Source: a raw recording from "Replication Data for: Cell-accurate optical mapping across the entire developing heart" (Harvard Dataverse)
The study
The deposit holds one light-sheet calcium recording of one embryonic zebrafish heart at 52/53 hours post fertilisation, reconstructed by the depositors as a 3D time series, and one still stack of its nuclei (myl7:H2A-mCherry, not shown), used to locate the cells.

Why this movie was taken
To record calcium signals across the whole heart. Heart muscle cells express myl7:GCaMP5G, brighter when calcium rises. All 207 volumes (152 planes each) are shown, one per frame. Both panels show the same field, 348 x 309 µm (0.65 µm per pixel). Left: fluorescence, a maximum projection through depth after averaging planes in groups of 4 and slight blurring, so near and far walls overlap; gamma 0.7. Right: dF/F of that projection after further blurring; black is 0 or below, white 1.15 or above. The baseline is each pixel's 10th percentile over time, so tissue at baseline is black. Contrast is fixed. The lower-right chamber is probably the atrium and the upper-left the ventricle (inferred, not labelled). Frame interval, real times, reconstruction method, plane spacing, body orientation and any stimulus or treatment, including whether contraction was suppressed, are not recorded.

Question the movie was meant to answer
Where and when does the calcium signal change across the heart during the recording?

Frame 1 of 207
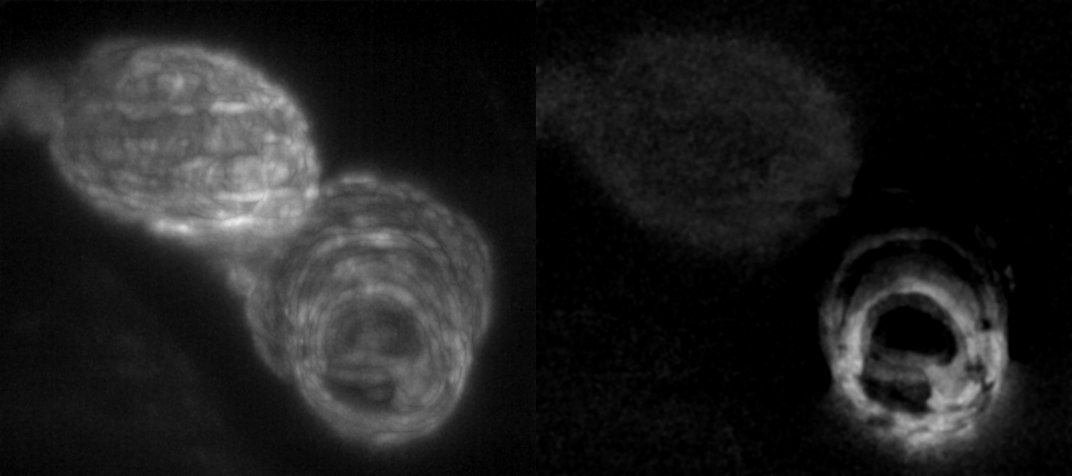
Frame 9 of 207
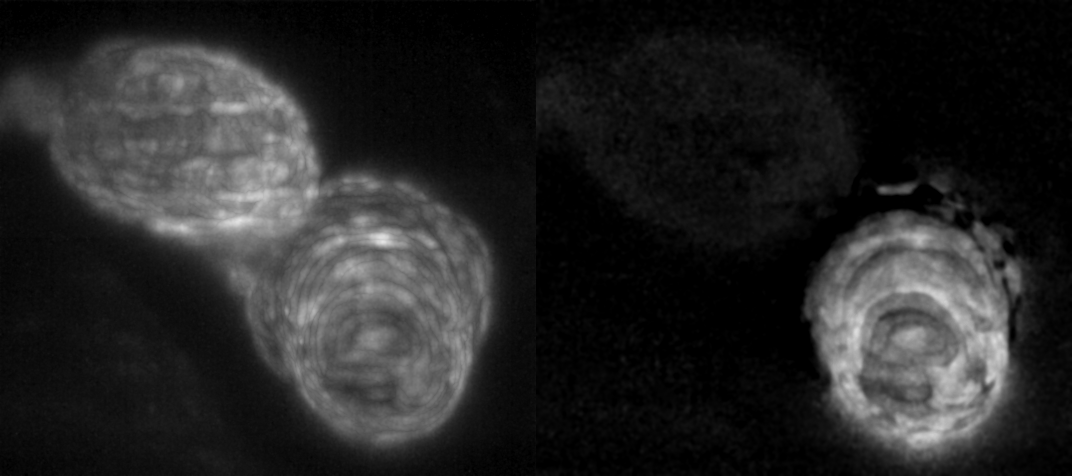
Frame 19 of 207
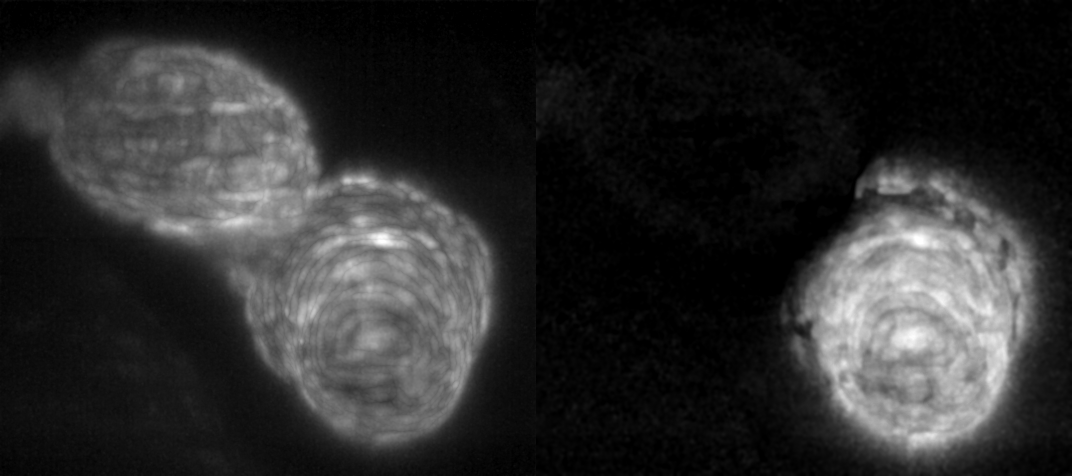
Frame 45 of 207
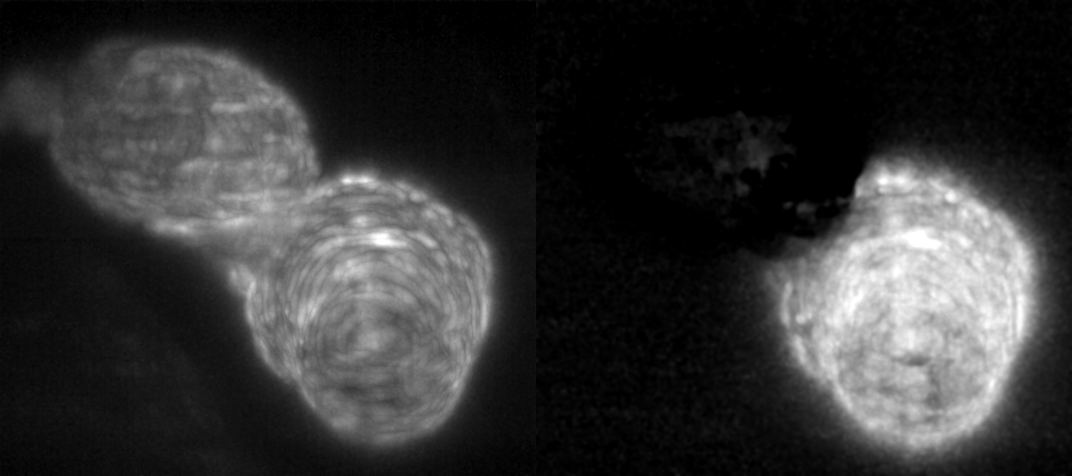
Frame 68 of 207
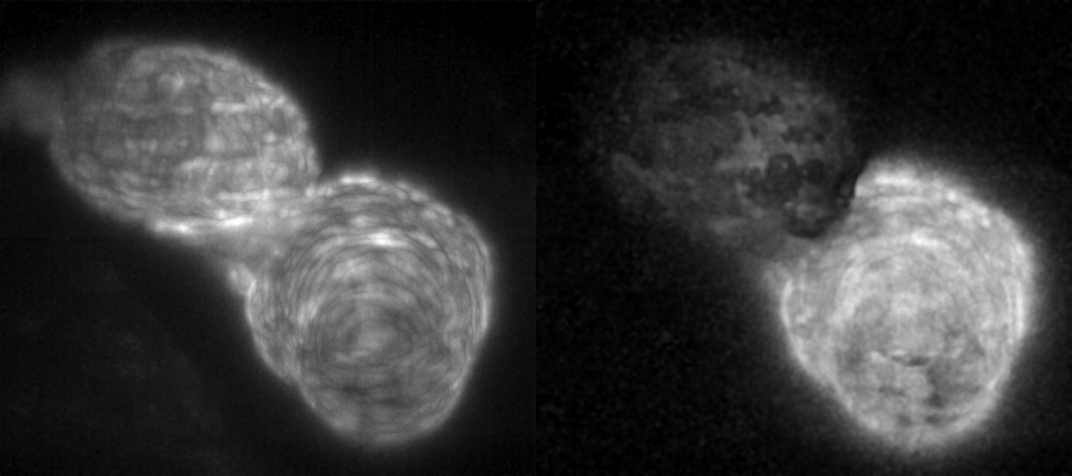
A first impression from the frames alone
Neighbouring inflow patches keep a sharp timing border through both activation and recovery. At frames 1-12 one interior patch stays dark beside an already bright patch, with an abrupt edge. Frames 195-207 repeat the arrangement. During recovery (about 59-148) contrast reverses across much the same edge: the early patch is darker and the late patch brighter. A reversal at a fixed border indicates a delay rather than a permanent difference in brightness. A line of weak coupling, where the wave has to detour, would produce it and could help shield pacemaker cells from the load of the atrium. Two different walls meeting in the projection would produce it too.

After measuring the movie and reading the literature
Sharp heart timing edge, probably two overlapping walls
A sharp timing edge at the entrance of one zebrafish embryo's heart is real in the picture, but it probably comes from the rim of the heart's inlet being drawn over the opposite wall, which lights up later; without depth, this could not be settled.

The heartbeat of a two-day zebrafish starts at the inlet of the atrium. In this movie, one part of the inlet end lights clearly before the patch beside it. The first reader asked whether this marks poorly coupled neighbouring cells. The test that would decide, timing on cells separated in depth, could not be run, because the movie flattens the heart.

The observation holds, for one edge in one heart over one cycle. The early patch rises 27 frames before the late patch and falls 27 frames earlier, with the same duration of about 90 frames. The reversal in recovery is therefore a delayed copy of the same transient. In 32 of 33 pixel rows, timing drops by at least 15 frames within 4 µm. The edge is in raw fluorescence, with no spliced frames or meaningful saturation. At the paper's sampling, inferred to apply, the delay is about 67 ms.

The projection alone could produce this edge. Each pixel shows the brightest tissue through the depth, so two walls share each position. At the seam, 28 of 33 pixels follow the larger of an early and a late trace, 5 their sum and none a single shifted trace. The edge is part of a near-closed outline, and the earliest activity sits on it. The simplest account, about 75% likely, is that the rim of the venous opening is drawn over the opposite wall.

Several measurements do not help that account. The fine texture of the early patch changes during early activation (0.23), which looked like a second wall appearing. But a one-wall simulation using the measured timing gave 0.19, and 21 of 83 later-firing tiles also changed, so this test separates nothing. The two-wall model fits badly inside the early patch, and the late patch fires slightly later at its centre than at its edge, as a detour might produce. The sharpness of the edge does not argue against weak coupling either, since a cell boundary is just as sharp.

The source paper, read afterwards, describes a ring of pacemaker cells at the inflow, slow conduction among the most proximal atrial cells and a smooth wave when mapped in 3D. It mentions no fixed border in the text read; its figures could not be viewed. Earlier work places a pacemaker ring at the adult sinoatrial junction, and finds the adult sinus venosus without myl7.

Weak coupling therefore gains no specific support but is not excluded, at about 10%. The deposited volumes and nuclei could settle it.

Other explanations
1. Weak coupling between adjoining cells of one wall, with a detour (about 12%). For: abrupt step, which a cell boundary would also give; slight edge-to-centre delay in the late patch; low-conductance connexins described in pacemaker tissue generally. Against: 28 of 33 seam pixels follow a maximum rather than a sum; ring-shaped outline; smooth 3D spread in the paper. Not excluded.
2. A real gap or fold in one wall, so that the patches face each other without touching (about 8%). Fits most data; needs depth.
3. Gradual slow conduction, as the paper reports for proximal atrial cells (about 2% for this edge). Against: a drop of 15-30 frames within 6 px. It may explain the slow spread inside the early patch (23 to 34.5 frames).
4. Plane-to-plane mis-synchronisation in the reconstruction (about 2%). Against: delay varies smoothly inside the patches and the border is curved. Cannot be tested here.
5. Baseline, saturation or display artefact (about 1%). Against: unsaturated, and present in fluorescence.

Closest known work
PMC5747520, opened: nearest. Source paper, very probably this recording. Same: ring-shaped inflow activation. Different: mapped cell by cell in 3D, smooth spread, no fixed border described. What is left as new is only the two-dimensional edge, which the projection alone can explain.
PMC3473062, passages opened: Isl1 pacemaker cells form a ring at the adult sinoatrial junction, with Isl1 cells at the 2 dpf inflow; the adult sinus venosus lacks myl7, in keeping with an unlabelled opening. No timing border in the passages.
PMC8487553, passages opened: transcriptome of the embryonic sinoatrial ring; slow connexin Cx32.3 was under-expressed there, no help to weak coupling.
PMC4244803 and PMC5584965, seen only in search: sinus-node source-sink balance and exit pathways, a conceptual parallel.

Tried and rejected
Texture change as proof of two walls: withdrawn after a one-wall simulation reproduced it and later tiles showed it too, including the outer side (0.60-0.70), left out of the first draft. The simulation is partly circular, since measured pixel timing may itself contain overlap; hence no discrimination either way. Edge narrower than a cell as evidence against weak coupling: withdrawn, because a cell boundary is equally sharp. Max model inside the early patch: fails. Stripe orientation, stripe continuity and wavefront direction: inconclusive. Invalid 10% rise times were not used. Searches surfaced no report of a fixed border at the embryonic zebrafish inflow; only titles and abstracts were searched.

